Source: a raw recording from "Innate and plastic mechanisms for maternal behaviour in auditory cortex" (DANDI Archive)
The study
Virgin female mice can learn to retrieve isolated pups while co-housed with a mother and litter. The authors imaged calcium in excitatory or inhibitory auditory cortex neurons of female mice during pure tones, pup calls and tempo-morphed calls, to ask how much call sensitivity is innate and how experience and oxytocin shape it.

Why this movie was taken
Mouse NV120 (C57BL/6) is a pup-naive virgin, never co-housed, in a control group for exposure to calls under the microscope on three consecutive days; this is day 2. Calls morphed in tempo (changed inter-syllable interval) were played; the file label suggests call 71b, listed as a prototype. Sound times are not stored. One grey panel shows in vivo two-photon imaging of a calcium indicator (type not recorded) in excitatory neurons; a cell brightens as calcium rises with firing. The clip has 230 frames, about 0.26 s apart, 0 to 58.62 s, excerpted from raw frames 932-1165 of 2020. A 5-frame (1.3 s) running mean and 1.1 px smoothing blur fast changes. Fine flicker is photon noise. Motion and bleaching are uncorrected; contrast is fixed; scale is not recorded; orientation may be rotated or mirrored.

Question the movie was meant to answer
Do excitatory neurons in a naive, non-co-housed female change in calcium signal while tempo-morphed pup calls are played, and if so which cells and when?

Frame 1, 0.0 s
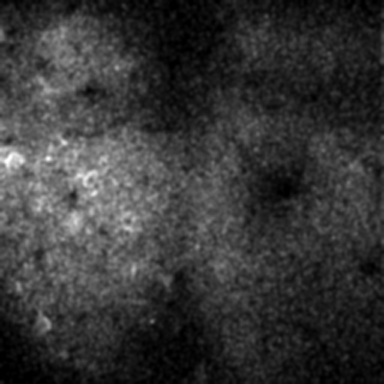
Excitatory neurons of the auditory cortex receive sound-driven input from thalamus and neighbouring cortical cells. When one fires, voltage-gated channels admit calcium, the indicator binds it, and the cell brightens for longer than the spikes themselves last, so each flash reports recent firing. Local inhibitory neurons, not labelled here, normally keep such responses brief and sparse. The experiment asks whether these cells, in a female without pup experience, respond to pup calls with altered syllable timing; in experienced females, other work links call responses to plasticity aided by oxytocin.

At this moment the tissue shows mostly a diffuse haze of neuropil, the mesh of dendrites and axons that carries indicator between cell bodies. A few somata stand out: one neuron forms a clear ring, as expected when indicator fills the cytoplasm but is kept out of the nucleus, while a brighter, more filled-looking cell lies at the edge of the field. That cell could be active, or could simply hold more indicator or resting calcium; one frame cannot decide. The dark patches and bands are probably blood vessels, or shadows of vessels above, and uneven labelling may add to them. Sound timing is unknown, so this serves as a reference state, not a proven silent baseline.

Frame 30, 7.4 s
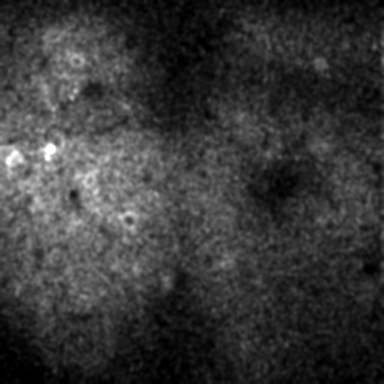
Excitatory neurons are firing on top of brief calcium rises shared across the whole patch. The neuropil, which pools signal from many dendrites and axons, lies about 8% above its quiet level at 0.5 s, returns almost to it by 2.6 s, and has climbed 5 to 13% again by 7.4 s. In visual cortex such neuropil changes are coherent over at least 200 µm (PMC5519560), so shared input is likely, though sound timing is unknown.

Single neurons add much stronger signals. The triangular cell near the lower edge loses most of its brightness by 2.6 s, as expected when spiking stops and pumps clear calcium. During the first shared rise a small body beside the central vessel-like gap peaks near 1 s, and a wedge-shaped soma with a thin process, beyond the large dark patch, peaks at 1.5 s. During the second, a compact body flares beside a small steady spot from 6.4 s, and a ring in the upper tissue and a faint far soma peak near 7.4 s.

The fine texture between active cells stays matched, so a change of focus is unlikely to explain this. The edge cell stays bright throughout, favouring high indicator or resting calcium.

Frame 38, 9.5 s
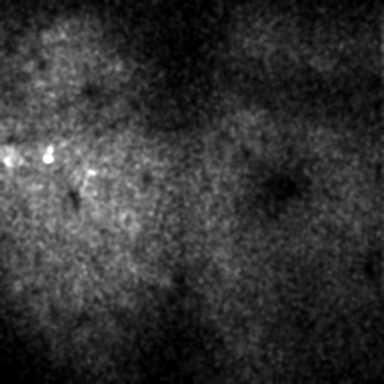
The shared calcium rise reaches its height and then collapses, and the local flares rise and fall with it. The central neuropil peaks about 13% above its quiet level at 8.7 s and is almost back by 9.5 s, while the upper ring and the far soma, which led this rise, fade from 8.2 s. Firing driven by common input and then cleared of calcium would behave this way.

Beside the bright edge cell, the upper compact body weakens from about 9.2 s while its lower partner, the once small steady spot, stays strong. Both have reached the display limit, so their true peaks are hidden; they could be two compartments of one tilted dendrite or soma, or two neighbouring cells with different calcium decay.

A curved process beside the central gap brightens between 8.2 and 9.0 s and then fades, probably a dendrite carrying a brief calcium rise. The gap's outline wavers no more than the grain of the picture allows, and the texture around it stays matched, so no shift in depth needs to be invoked. Without sound times this cannot be called a call response.

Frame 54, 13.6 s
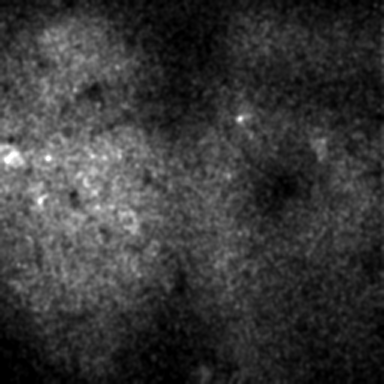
The patch falls quiet and is then recruited again, with several separate neurons or processes brightening as the neuropil rises. The central neuropil sits slightly below its usual quiet level from about 10 to 12 s, then climbs to about 8% above it by 13.6 s. The upper body of the bright pair has faded by about 11 s, while its lower partner stays bright to the end of the interval, so calcium is cleared from the two parts at different rates or the lower one keeps firing.

A compact spot across the dark band starts to rise slowly from about 11 s and steeply from 12.8 s. The small body beside the gap and the wedge-shaped soma farther out join it from about 13.3 s, and a body at the very bottom of the field has risen with them. The small body and wedge also brightened with the patch near 1 s.

The texture between these cells stays matched, so shared input to a small group of neurons fits better than a new focal plane. Sound or a change in arousal could supply that input; without sound times this cannot be called a pup-call response.

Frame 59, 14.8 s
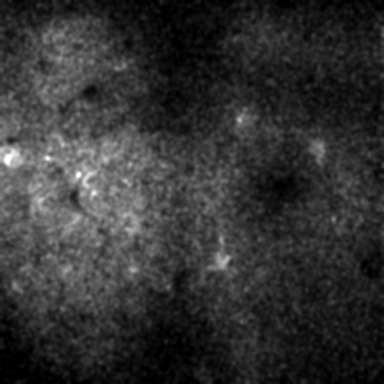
The recruited neurons reach their peaks just as the shared neuropil signal subsides. The central neuropil falls from about 8% above its quiet level to that level by 14.8 s, yet the wedge-shaped soma peaks at about 14.3 s at roughly twice its resting brightness and the small body beside the gap peaks at about 14.1 s. The compact spot across the dark band is already dimming by 14.8 s. Somata reporting spikes driven by earlier input could lag in this way, although indicator kinetics and frame averaging make the order uncertain.

Below the dark central patch an angular soma appears from 13.8 s, peaks near 14.6 s and shows a thin process, a shape consistent with a pyramidal neuron and its dendrite. It is a late member of the same event. A short body at the rim beside the gap also brightens from about 14.1 s.

The texture of the surrounding tissue stays matched while these cells change, so calcium is a better explanation than a new depth, though a small axial shift cannot be excluded. The cause, whether call, other sound or internal state, remains unknown.

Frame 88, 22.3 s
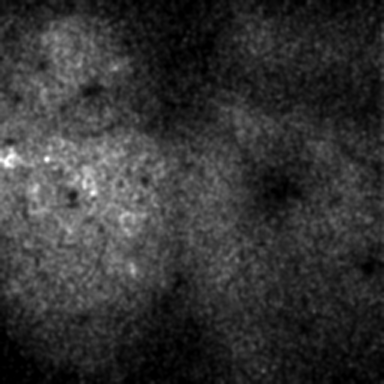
The recruited neurons clear their calcium, a weaker shared rise follows, and the patch then stays quiet for several seconds. The wedge-shaped soma fades with a time constant near 1 s, and with the compact spot and small body is close to rest by about 17 s. The angular pyramidal-like cell lingers longer, as expected if it held more calcium or fired on. This smooth decay from separate cells fits calcium clearance; the tissue texture stays matched throughout.

The neuropil rises again by about 6% at 16.9 s, this time with different cells. A spot on the far side of the central cluster is bright from 15.9 to 17.2 s and fades within a second. The body above the small steady spot follows, peaking near 17.7 s and fading by about 19 s, and the upper ring strengthens at about the same time. The wedge and its companions do not join, so successive population events recruit different subsets.

From about 18.5 to 22.3 s the neuropil stays near its quiet level and no traced neuron clearly brightens. The curved process beside the gap looks more like a closed ring at 22.3 s, so it may be a soma's cytoplasmic rim.

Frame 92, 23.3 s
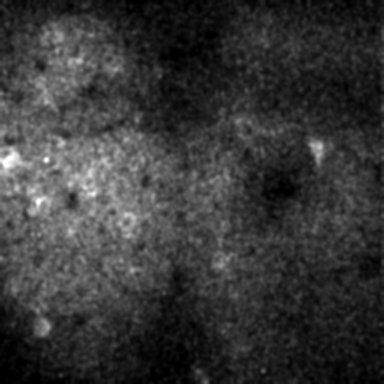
A new population event begins, and it recruits several of the neurons that fired around 14 s. The neuropil climbs from its quiet level at 22.3 s to about 7 to 10% above it by 23.3 s. The wedge-shaped soma with its tapering process brightens steeply from 22.8 s, to about twice its resting level by 23.3 s, and the small body beside the central gap rises with it. Temporal averaging would stretch an abrupt onset into a ramp of this length.

The rounded neuron near the lower edge joins, nearly tripling by 23.3 s. It lies where the triangular cell stood at the start, so it is probably the same neuron firing again. The angular pyramidal-like cell and the body at the bottom of the field also start to rise, whereas the compact spot across the dark band brightens only modestly this time.

The texture between these cells does not change as they appear, so a new focal plane is unlikely. Repeated joint recruitment suggests an ensemble with shared input or mutual connections, but the movie does not show what triggers it, and no call response can be assigned.

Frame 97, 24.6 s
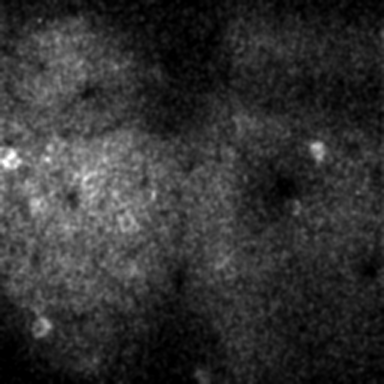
The recruited neurons peak and begin to clear their calcium as the shared signal ends. The neuropil is back at or slightly below its quiet level by 24.6 s. The rounded neuron near the lower edge peaks at about 23.8 s, more than three times its resting brightness, and then dims; the wedge-shaped soma peaks near 24.1 s at almost three times rest. The small body beside the gap peaks at 23.6 to 23.8 s and fades by 24.6 s, and the angular pyramidal-like cell gives a smaller rise at 23.8 s than it did near 14.6 s.

As the rounded neuron dims, its soma resolves into a bright rim around a darker centre, clearest at 24.6 s. Indicator confined to cytoplasm and kept out of the nucleus explains that, and less glare from the rim makes the centre easier to see; no movement in depth is required.

The bright edge cell also shows dark pockets, so its earlier filled look need not mean a filled nucleus. Firing in several cells within about half a second supports shared drive, but no call can be assigned as its source.

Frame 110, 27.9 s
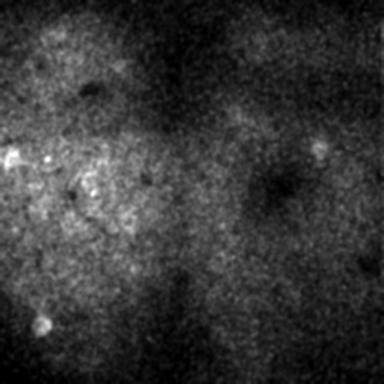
The rounded neuron near the lower edge fires again on its own before the next shared rise begins. Its signal falls to about twice rest by 25.1 s, recovers to about three times rest at 26.4 s, and declines again to 27.4 s, while the neuropil around 26.4 s stays at its quiet level. This cell can therefore fire without the rest of the patch, from its own inputs or as part of a burst. A stalk reaching from the soma brightens with it near 26 s, consistent with calcium entering the base of a dendrite.

The wedge-shaped soma decays to 26.6 s without that second peak, then starts to rise again by 27.6 s. By 27.9 s the neuropil has climbed about 4 to 13% above its quiet level in different parts of the patch, the rounded neuron is brightening for a third time, and a compact spot below the rim beside the gap has strengthened.

The upper tissue matches its usual texture less well for a moment near 25 s, so a slight local shift is possible there, but the central tissue does not show it. No call response can be assigned.

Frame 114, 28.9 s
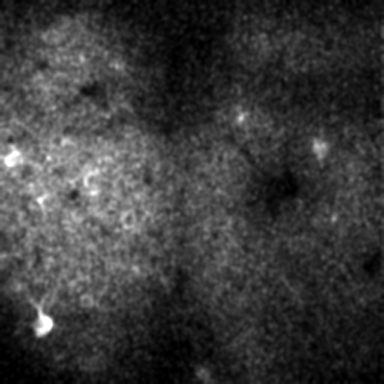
The patch undergoes its strongest shared rise so far, and the rounded neuron near the lower edge fires hardest within it. The central neuropil reaches about 16% above its quiet level at 28.9 s. The rounded soma reaches the display limit by about 28.7 s, at least five times its resting brightness, while its stalk doubles and opens into a forked dendrite reaching into the neuropil. Spikes that raise somatic calcium and spread back into proximal dendrites would produce this joint rise, added to calcium left from its earlier firing.

The wedge-shaped soma, the small body beside the central gap, the compact spot across the dark band and the body at the bottom of the field all brighten in the same second, as several of them did near 14 and 23 s. A faint ring also emerges near the bright neuron. The tissue slides slightly sideways, but its texture stays matched, so renewed recruitment of one ensemble explains the recurrence better than a revisited depth.

The body movement behind such a slide, a change in arousal, or sound could each accompany the event; the movie cannot link it to a call.

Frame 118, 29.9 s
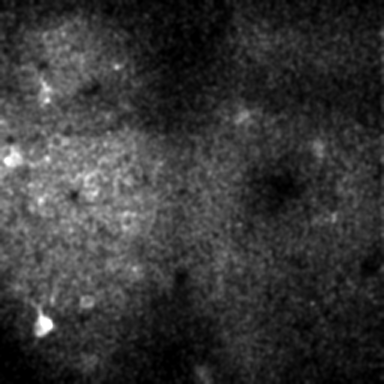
The shared rise is ending, while the rounded neuron near the lower edge keeps its high calcium. The central neuropil falls from about 16% to 6% above its quiet level between 28.9 and 29.9 s. The wedge-shaped soma, the small body beside the gap and the compact spot across the dark band all peak by about 29.2 s and then dim, as expected when spiking stops and pumps clear calcium.

The rounded soma stays at the display limit, so any early fall is hidden, but its stalk and the thin branches begin to weaken. Thin dendrites generally clear calcium faster than the soma, so this fits the aftermath of firing.

Two elements peak later than the rest. The small ring near the bright neuron is clearest near 29.7 s, and an elongated body beside the upper gap, faint at 29.2 s, becomes a beaded streak by 29.7 to 29.9 s. The streak is probably a dendrite with a local calcium rise, or the edge of a soma. The surrounding texture stays matched, so entry into focus is less likely. Nothing here ties firing to a call.

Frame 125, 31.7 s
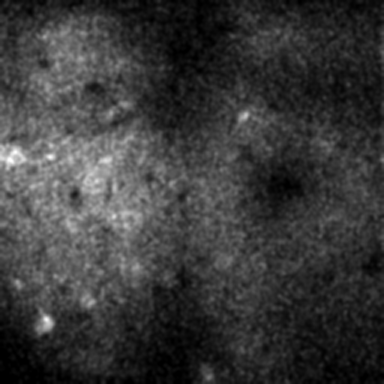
The rounded neuron near the lower edge starts to clear its calcium just as another shared rise begins. Its soma stays at the display limit until about 30.5 s, then dims steadily to 31.7 s, while the stalk weakens to a stub. Its third rise and the start of its fall have now lasted about four seconds, plausible for calcium accumulated over a burst of spikes. Unevenness across the soma is expected where the rim is cut more thickly on one side.

The neuropil has returned to its quiet level by 30.7 s and is climbing again by 31.7 s. The compact spot across the dark band rises with it, but the wedge-shaped soma does not, so this event recruits a different subset. The beaded streak beside the upper gap has faded by about 31.2 s.

From about 31 s the whole tissue begins to slide sideways and the lower ringed neuron blurs. The rounded neuron's fall begins before most of this movement, which favours calcium clearance, but movement could add to it. The slide may mark a body movement, so sound, movement or arousal could each have driven the new rise; no call response can be assigned.

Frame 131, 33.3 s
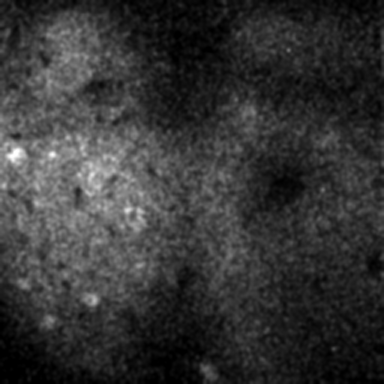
The whole tissue slides sideways by roughly a third of a soma's width while a shared calcium rise peaks and passes. The neuropil is about 10% above its quiet level in the centre and 20% above it in the upper tissue at 32.0 s, and within 2 to 7% of it by 33.3 s. A body movement may underlie the slide; in auditory cortex some neurons are modulated by small movements, and sounds can trigger such movements (PMC13326863), so movement, arousal and sound cannot be separated here.

Followed as it moves, the rounded neuron near the lower edge dims smoothly with a time constant of about 1.5 s, to less than twice rest by 33.3 s, and its stalk disappears. That decay is plausible for calcium clearance and survives allowance for the sideways shift. By contrast, the small ringed neighbour, the compact spot across the dark band and the body at the bottom of the field peak between 32.3 and 32.8 s, so neighbouring cells are not simply fading together.

The tissue texture matches poorly during the slide itself, so the broken look of the lower ring, and the brighter rim beside the gap near 32.8 s, are less certain. No call response can be assigned.

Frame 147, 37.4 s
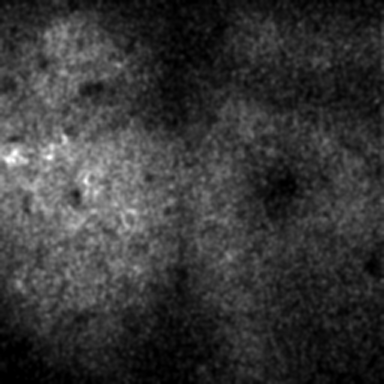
The tissue slides most of the way back and the neurons that fired during the previous events finish clearing their calcium. It stays displaced until about 34.3 s and has largely returned by 36.3 s. Once the fast movement stops, the texture again matches its usual pattern even while still displaced, so the same plane of tissue is in view.

The rounded neuron near the lower edge approaches rest by about 34 s, with a weak remainder to about 36 s, and its small ringed neighbour reaches rest by about 35 s. The wedge-shaped soma had already faded before this interval. These staggered declines fit separate calcium clearance better than a set of cells leaving focus. The lower ringed neuron shows a crisp cytoplasmic rim around its dark nucleus by 36.1 to 36.6 s, now that movement blurs it less.

A point beyond the steady spot is bright from 33.8 to 34.8 s and fades over the next two seconds, perhaps a dendritic signal. The neuropil rises about 6% at 35.8 s with no strong cell, and is rising again at 37.4 s as a short branched streak brightens above the steady spot. No call response can be assigned.

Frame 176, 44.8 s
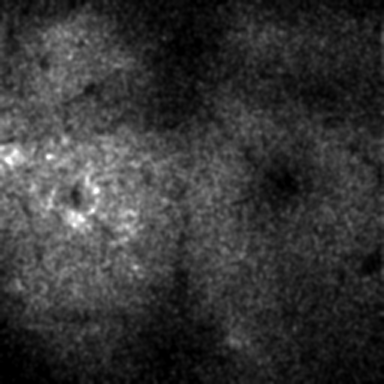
A strong shared calcium rise opens this interval, and local firing beside the central gap follows. The neuropil peaks about 9 to 16% above its quiet level at 38.1 s and is back by 39.9 s. The body above the steady spot and the faint far soma peak together at 38.1 s, as they did near 7.4 s, and the small ringed neuron near the lower edge peaks at about 38.4 s. The wedge-shaped soma stays dim, so this looks like a second recurring group.

A compact body at the gap's edge is barely visible at 41.0 s, intense at 42.2 s, then weakens smoothly to 44.3 s. Steep rise and slow decay suggest calcium in a dendrite base or part of a soma. An irregular patch below the gap brightens at 40.7 to 41.7 s, nearly disappears by 43.5 s and returns at 44.8 s, with a faint far body accompanying it both times. A curved process beside the gap joins the second time, and a spot on the far side of the cluster, last bright at 16.6 s, flares near 44 s.

The texture between cells stays matched, and the edge cell shows a rim around a dark nucleus. No call response can be assigned.

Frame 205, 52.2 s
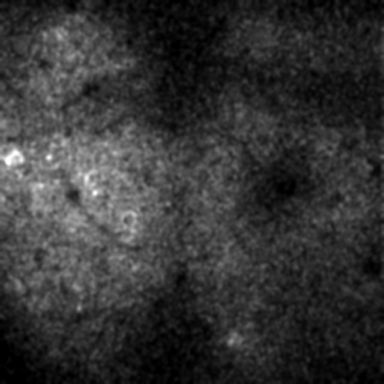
The neuron, or part of one, beneath the central gap loses its signal over about six seconds, as expected if firing tapers off and calcium is cleared. Its patch peaks at 45.1 to 45.8 s at about twice its resting brightness, is much weaker by 47.9 s, and is close to the neuropil by 52.2 s. A neuropil rise of about 8% accompanies the peak in the labelled tissue near it, but hardly appears on the far side, so this event is more local than earlier ones.

The compact body at the gap's edge declines less simply. It stays bright to about 48.9 s, drops by 49.4 s and partly recovers by 50.9 s, which suggests repeated firing in a cell or dendrite distinct from the patch. A spot at the far side of the central cluster flares at 50.4 s and fades within about a second, as it did near 40.2 s.

The far body fades by 48.4 s and returns from 51.5 to 52.2 s without the patch, so the two are not firmly linked. The texture between cells stays matched while all this happens, so a depth drift is unlikely. No call response can be assigned.

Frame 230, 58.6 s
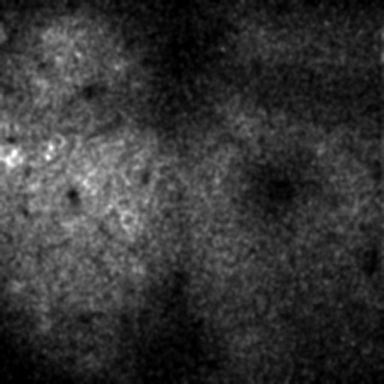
One last shared calcium rise recruits the rounded neuron again before the clip ends. The far body fades from about 53 s and the neuropil stays quiet to about 55.5 s. The neuropil then climbs about 5 to 9% above its quiet level at 56.8 s. The rounded neuron near the lower edge brightens with it from 56.1 s, peaks at about twice rest at 57.1 s and declines by 58.6 s, as if firing briefly and clearing calcium. A cell at the border of the upper tissue rises about threefold over the same second, and the rim beside the central gap strengthens and closes into a ring, supporting a soma.

The central texture matches slightly less well near 56.5 s, so a small movement may accompany the event; it does not account for the later decay of these cells.

After the shared rise subsides, a second compact body brightens above the steady spot from 57.6 to 58.6 s, as it did near 7.4 and 38.1 s, with a faint ring beside it. It may be part of that soma's rim or a nearby dendrite. Patch-wide rises have recurred through the clip, but without sound times none can be identified as a call response.

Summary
Excitatory neurons in auditory cortex admit calcium when they spike, and the indicator reports this until pumps clear it. Here the patch repeatedly shared brief calcium rises: the neuropil brightened by roughly 5 to 20%, for one to three seconds at a time, most clearly around 0.5, 7 to 9, 13.8, 16.9, 23.3, 28.9, 32.0, 38.1 and 56.8 s. Single neurons added much larger signals, mostly during these rises, and different rises recruited different subsets. The far wedge-shaped soma and the small body by the central gap rose near 1, 14, 24 and 29 s; the body above the steady spot and a faint far soma rose near 7.4 and 38.1 s. The rounded neuron near the lower edge was bright at 0 s, fired at 23.8, 26.4 and 28.9 s, decayed with a time constant near 1.5 s, and returned at 57.1 s. Later, local firing continued beside the central gap. The tissue slid sideways at 31 to 36 s, but texture between active cells otherwise stayed matched, so focus shifts explain little of the activity.

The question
Yes, calcium signals changed, both across the patch and in identifiable cells. The clearest is the rounded neuron, whose soma rose at least fivefold with its dendrite at 28.7 to 28.9 s, and which also fired at 26.4 s without a shared rise. About three times as many of the traced cells were active during the highest quarter of neuropil signal as otherwise. The shared rises came at irregular intervals, and similar ones appear in other recordings from this mouse, two other naive mice and one pup-experienced female, so they are not specific to this animal. Sound, movement, arousal or spontaneous network activity could drive them. Without sound times, the movie cannot say whether any cell responded to calls, and a small axial shift or change in excitation cannot be fully excluded as a contributor.

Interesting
1. The rounded neuron sits where the triangular soma stood at 0 s and where a faint cell returned at 57.1 s, so it is almost certainly one cell firing repeatedly. It might respond to particular calls or simply burst; I have no strong preference. Aligning its transients to the sound log over repeated presentations would decide.

2. Two groups seem to recur: the wedge with the small body, sometimes joined by the compact spot, and the body above the steady spot with the far soma. They may be ensembles with shared input. I have moderate confidence, because each group was seen only two to four times. The full recording should show whether they persist in silence, and whether different tempos favour different groups.

3. The sideways slide coincided with a shared rise at 32.0 s, but other rises came with little movement. In other mice some auditory cortical neurons change their firing with small movements, and sounds can trigger such movements (PMC13326863). I am fairly sure of the slide and unsure of its cause. Synchronised video, pupil and sound records would separate movement from hearing.

